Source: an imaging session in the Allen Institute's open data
# Many somatostatin cells in a mouse's visual cortex answered a picture once they had met it before

When this mouse saw a picture for the first time, the largest group of somatostatin (Sst) inhibitory cells recorded in its visual cortex barely reacted. When the picture came back a few minutes later, they answered it. By its third visit they were responding as strongly as they would for the rest of the hour. The change belonged to each picture separately: a newcomer in the seventh minute met the same silence as the first picture had, while pictures already seen were driving the cells.

Even that grown response was a small part of what the cells could do, as a short film at the end of the session revealed. And two minorities followed different rules. One responded strongly to single pictures from the start. The other was most active when the screen was blank.

## The cells and the experiment

Sst cells are known from other work to inhibit the dendrites of pyramidal neurons, where feedback from other areas arrives. They are excited by surrounding pyramidal cells and respond well to large stimuli. They inhibit, and are inhibited by, a second class of interneuron, the VIP cells. When Sst cells are quiet, pyramidal dendrites are thought to be more open to input and to plasticity.

This session, from the Allen Institute's Visual Behavior project, followed 40 Sst-labelled cells in one adult male mouse by two-photon calcium imaging. Thirty lay in primary visual cortex (V1), at nominal depths of 61, 152, 218 and 284 µm. Ten lay in the neighbouring lateral area (LM), at 228 and 284 µm. Activity is given as the percentage rise in fluorescence above rest (ΔF/F). A silent cell reads about 3% through noise alone. A flash response is the extra rise from just before the flash.

The mouse had learned to lick for water when a repeatedly flashed picture changed. On this day all eight pictures were new to it. Each flash lasted 0.25 s and was followed by 0.5 s of grey, and about 4% of flashes were omitted. A run of flashes of one picture is called an encounter here, and each picture had 36 to 40 encounters. Five minutes of grey screen preceded and followed the hour of pictures. Ten showings of a 30-second film came last.

The first five changes brought free water. The mouse worked for about 19 minutes, catching 28 of the next 65. It then caught only 1 of 229, although it went on running. In the most strongly driven cells, responses reached half height 0.14 to 0.24 s after flash onset and peaked just before 0.3 s.

## 1. Most cells used little of their range on the pictures

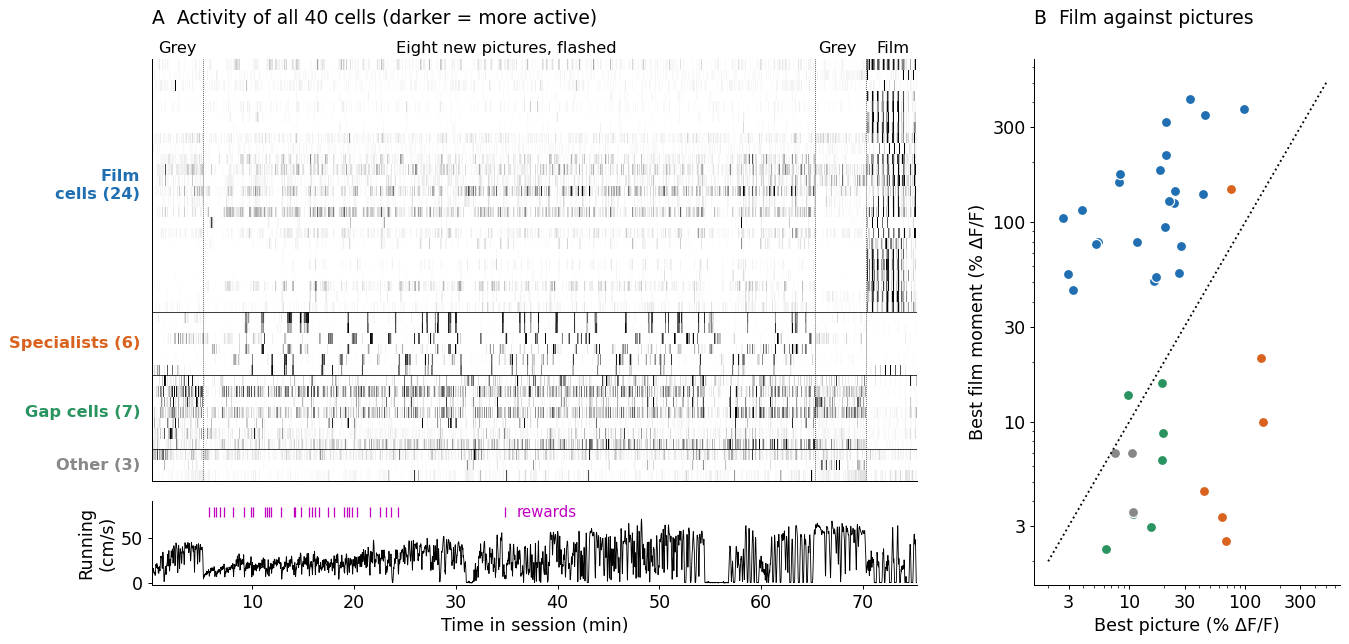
The cells fell into three descriptive groups, with three cells left over. Twenty-four "film cells" repeated their response from one showing of the film to the next (median correlation 0.73). Six "specialists" responded strongly to one or two pictures. Seven "gap cells" lost activity at each flash.

The film cells were not blind to the pictures, since 19 of them had a reliable flash response. But the median cell reached 19% for its best picture and 120% for its best moment of film, both measured on trials not used to choose them. The film offers more moments to choose from, yet the best of eight random ones still gave 80%. Their detectable calcium events rose from a median of 0.9 per minute during the pictures to 25 per minute during the film, and nearly doubled in size. The film occupied 7% of the recording and held 78% of the median film cell's summed events.

Running does not explain the difference. At 30 to 50 cm/s the film cells averaged 7% on grey, 10% during pictures and 49% during the film. The last minutes of pictures, when the pupil was as wide as in the film, gave 11%. The diffuse glow around the cells, the neuropil, was subtracted throughout and changed far less than they did.

Excitatory synapses onto Sst cells are known to strengthen during sustained firing, so continuous moving scenes should suit these cells better than brief flashes. Duration may not be the whole reason: the first quarter second of film raised the film cells more than almost any of the 4,603 flashes, although it followed five minutes of grey. The film also differed in content and, unlike the pictures, had probably been seen on earlier days. These causes cannot be separated here.

## 2. Each picture recruited the cells within two returns

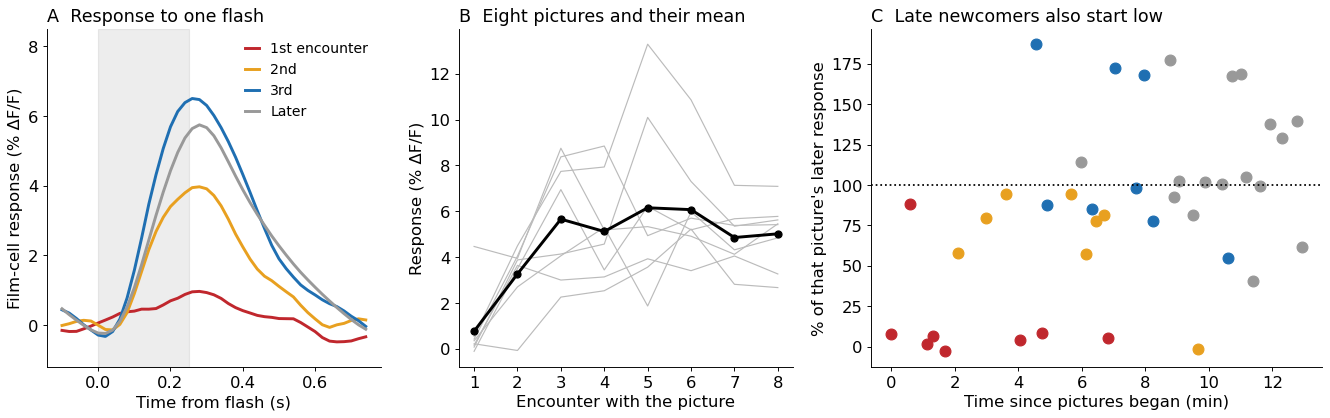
Over the first ten flashes of a first encounter, the film cells' mean flash response was 0.8%. It was 3.3% at the second encounter and 5.7% at the third, against 4.9% for all later ones. For seven of the eight pictures the first response was a sixth of the later one or less. The shortfall appeared in 21 of the 24 cells, in both V1 and LM, and was individually reliable in 15. None of 10,000 random selections of encounters gave so low a mean. The cells were really quiet, and not too active to rise further: their overall level was 3.7% in first encounters and 10% later.

The start of a task brings surprise, licking and slow running, any of which might quieten Sst cells. The order of the pictures provides a control. Three pictures first appeared four to seven minutes into the task, interleaved with nine encounters with pictures already seen. The newcomers drew a tenth or less of their eventual response on average, and the returning pictures 101%. Running speed was 15 and 16 cm/s in the two cases, licking and gaze were similar, and pupil diameter differed by 1%. Reward was not the cause either, since rewarded later encounters drew a full response.

The growth showed mainly between encounters. A first encounter lasted a median of 24 s, and in the four that exceeded 30 flashes the late response still averaged below 2%. When the picture returned, one to five minutes later, its very first flash evoked 4.7% on average. This may mean that the change needs a pause. Alternatively, learning during the first encounter may have been hidden by the ordinary fading of responses with repetition. Two pictures broke the pattern: one drew 88% of its later response immediately, and another drew nothing until its third encounter.

Other work has shown that Sst cells in layer 4 of V1 become more active as a grating grows familiar over days (Hayden and colleagues, 2021). In the present task, VIP cells are driven by novel pictures and suppressed by familiar ones (Garrett and colleagues, 2020). This session shows a picture-specific step that typically takes less than a minute of total viewing. A plausible mechanism is that a never-seen picture drives VIP cells hard enough to hold Sst cells down, and that this drive soon wanes. Rapid strengthening of the pyramidal inputs carrying that picture would also fit. Neither partner was recorded.

## 3. The film recruited V1 and LM together, and running amplified it

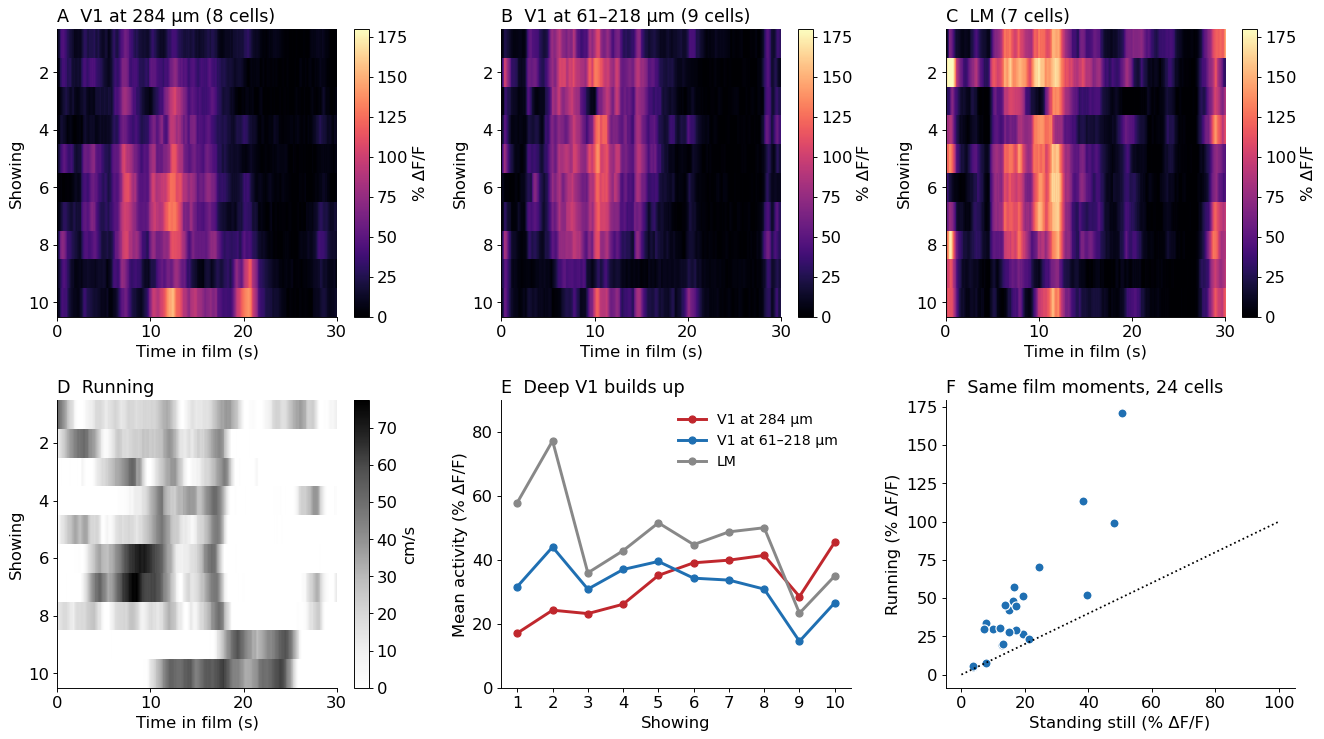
The film cells broadly agreed about which parts of the film mattered. The stretch from 5 to 15 s held 62% of their activity, and from 22 to 27 s they were almost silent as a group. The time courses of two cells had a median correlation of 0.39, against about zero when shifted in time. The LM average matched the upper V1 average with a correlation of 0.84, and the deepest V1 cells with 0.62. Picture preferences were unrelated, with a median correlation of −0.03. The cells therefore shared a broad drive during the film while keeping their own tastes among pictures.

The mouse's behaviour was also tied to the film. In seven consecutive showings it stopped running between 18.0 and 19.1 s. This supplied part of the shared rhythm: allowing for running lowered the correlation between cells to 0.27. But with only running periods counted, the cells still averaged 79% in the busy stretch and 6% in the quiet one.

Running acted as a gain. At the same moments of film, the cells averaged 45% when the mouse ran and 19% when it stood, a ratio that none of 500 reshufflings of the showings reached. Flash responses roughly doubled too, from 2.1% to 4.7%. The pupil widened with running, so arousal may be the real factor.

This agrees with reports that locomotion raises the visual responses of Sst cells (Pakan and colleagues, 2016; Dipoppa and colleagues, 2018). The likely reason is that Sst cells pool the output of many pyramidal cells, whose visual responses grow during running. Dipoppa and colleagues also found a rise on a grey screen. The film cells showed none, but the mouse stood still there for only about 18 s.

## 4. The deepest V1 cells built up as the film repeated

The eight film cells at 284 µm in V1 averaged 17% on the first showing and 41% on the eighth. Five of them climbed almost steadily, and two roughly quadrupled. Over the same showings the shallower V1 film cells went from 32% to 31%, and the LM cells from 58% to 50%. The divide was not sharp, since four of the nine shallower cells, all weaker responders, also grew. All three sets dipped on the ninth showing, when the mouse stood still through the busy stretch. On the tenth the deep cells reached their highest level.

The mouse ran more slowly on the eighth showing than on the first. With only matching film moments during running compared, the deep cells still doubled from the first two showings to the sixth through eighth, while the other two averages fell by 10 to 20%. Their resting brightness changed by about 10% at most, which argues against a drift of focus.

These cells also handled picture changes differently. Their response jumped from 4.3% on the last repeat of the old picture to 9.6% on the first flash of the next. Shallower V1 film cells dipped, from 1.5% to 0.8%. LM film cells peaked one flash late, going from 6.0% to 7.2% and then 10.8%. The pattern persisted after the mouse stopped working.

So the deep cells faded over seconds of repetition yet grew over minutes. One guess is that they are a distinct subtype, near the border of layer 4, whose inputs depress quickly and strengthen slowly. All eight lay in one field of view, however, so a local peculiarity could pass for an effect of depth.

## 5. Six specialists responded from the first encounter

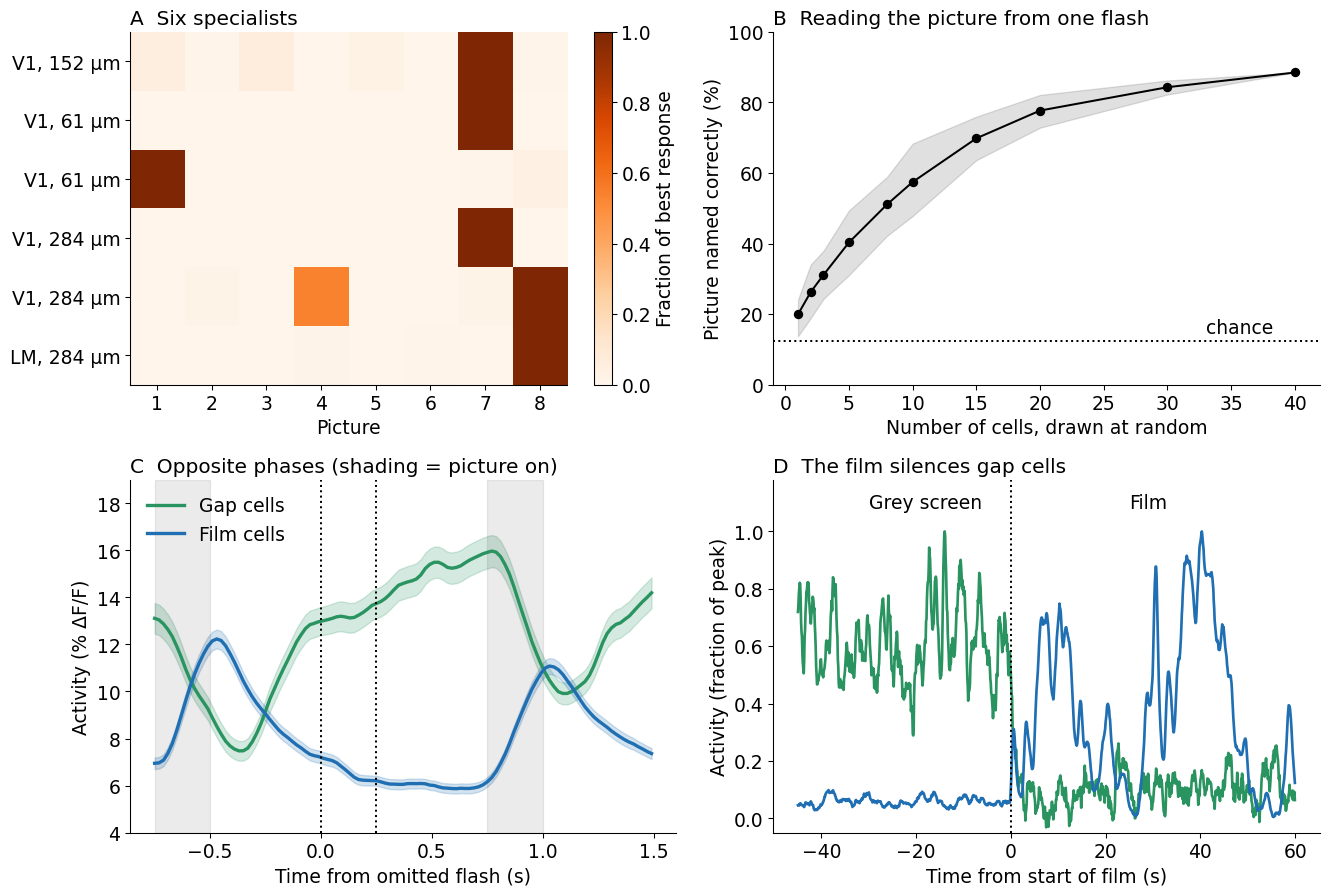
Sst cells are often treated as broadly tuned, but six cells had extremely selective flash responses. Their preferred picture evoked 20 to 73%. In five of them the second-best picture evoked less than a tenth as much, and in the sixth about half. On a sparseness scale where 1 means responding to a single picture, they scored 0.87 to 1.00. The 16 film cells with sizeable flash responses had a median of 0.59. The preferences were the same in separate halves of the encounters. One deep specialist was less exclusive than it looks, being also active between the flashes of three other pictures.

The specialists, which between them preferred only three pictures, largely escaped the first-encounter silence. They gave a median 89% of their later response straight away, with a range of 57 to 149%. Five gave little or nothing to the film, and the sixth responded during one brief passage. Three preferred the same picture, but they lay at different depths and positions and shared only modest flash-to-flash fluctuation (correlation at most 0.35), so they appear to be separate cells.

Their immediate response shows that these new pictures were reaching the cortex while the film cells were quiet. Such selectivity could arise from a few strong, similarly tuned inputs and a high threshold. Their identity is uncertain, though. This mouse line labels some other neurons, including about 3% parvalbumin cells in upper V1 and 6 to 10% elsewhere (Hu and colleagues, 2013), and a few stray pyramidal cells cannot be excluded.

## 6. Seven cells were active in the gaps

The gap cells ran in opposite phase to the rest. Their fluorescence fell after each flash began, reached its lowest point at 0.3 to 0.5 s, and recovered during the grey interval. The dip was present with or without subtraction of the neuropil. They made up 6 of the 14 cells at 61 and 152 µm and only 1 of the 26 deeper cells. Four lay at 61 µm, unusually shallow for Sst cell bodies.

When a flash was omitted, the six V1 gap cells stayed active, and four of them climbed clearly higher. The strongest reached 31%, against 9% at the end of an ordinary gap. The one LM gap cell fell instead, as a cell driven by picture offset would. The film cells, as a group, simply lost their response.

A rise during an omission resembles a signal of broken expectation, but release from suppression could explain it. The gap cells were already active on the plain grey screen, before any rhythm had begun. Their activity in the gap also depended on which picture was being repeated, consistently so across separate encounters (correlations 0.83 to 0.99), which suggests a sensory rebound.

They fell silent within about two seconds of the film's start, as the mouse also slowed to a halt. Standing still roughly halved their activity during the pictures, but it does not explain this silence. During running they averaged 14% on grey and under 5% in the film, close to the noise floor, and all seven fell. They came back only in the last two showings, when the mouse ran fast through the stretch in which the film cells were quiet. Slower running there on the first showing had brought no such return.

This profile of activity on grey, suppression by pictures and ramping in omissions resembles that reported for VIP cells viewing familiar pictures (Garrett and colleagues, 2020). A guess is that the gap cells are inhibited by visually driven interneurons. The film cells are unlikely to cause the flash dip, which was already present in first encounters, when they barely responded. If the gap cells are true Sst cells, some dendritic inhibition is strongest when there is nothing to see.

## 7. Sparse activity still identified the picture

In an average flash cycle only 1.8 of the 40 cells produced a detectable event, against 5.9 in an equal stretch of film. Yet graded fluorescence depended on the picture in 38 cells. From one flash, a linear readout tested on separate parts of the hour named the picture 88% of the time, where chance is 12.5%. One randomly chosen cell gave 20%, five gave 40%, ten gave 57% and twenty gave 78%. Without the specialists the score was still 82%.

Two results temper this. On the first flash after a change, when calcium from the previous picture lingers, accuracy was 66%. And the neuropil alone gave 79%, so the information was not confined to these cell bodies. That glow probably comes largely from Sst dendrites and axons, though it may include light from the screen.

The cells also reported locomotion. Together they ranked a moment of brisk running above a still one 96% of the time, and the best single cell, a gap cell, did so 89% of the time. They said little about the task. The film cells' response to a change did not differ reliably between hits and misses, and a dip after hits was accounted for by the mouse slowing to drink. Their flash response barely moved when the mouse gave up, from 5.3% to 4.8%. This fits cells that mainly sample local visual activity, scaled by the animal's state.

## What this suggests about the circuit

In this one mouse, the largest group of Sst cells was governed by what was on the screen, whether the animal was running, and whether it had seen that picture before. If their calcium reflects their output, pyramidal dendrites received little inhibition from them during the first half minute with a new picture, and markedly more on its return. That interval could be a window in which the cortex learns the picture, but this is a guess, resting on eight first encounters. A whole-session average would hide the interval almost entirely, along with the specialists and gap cells that behave so differently under the same genetic label.

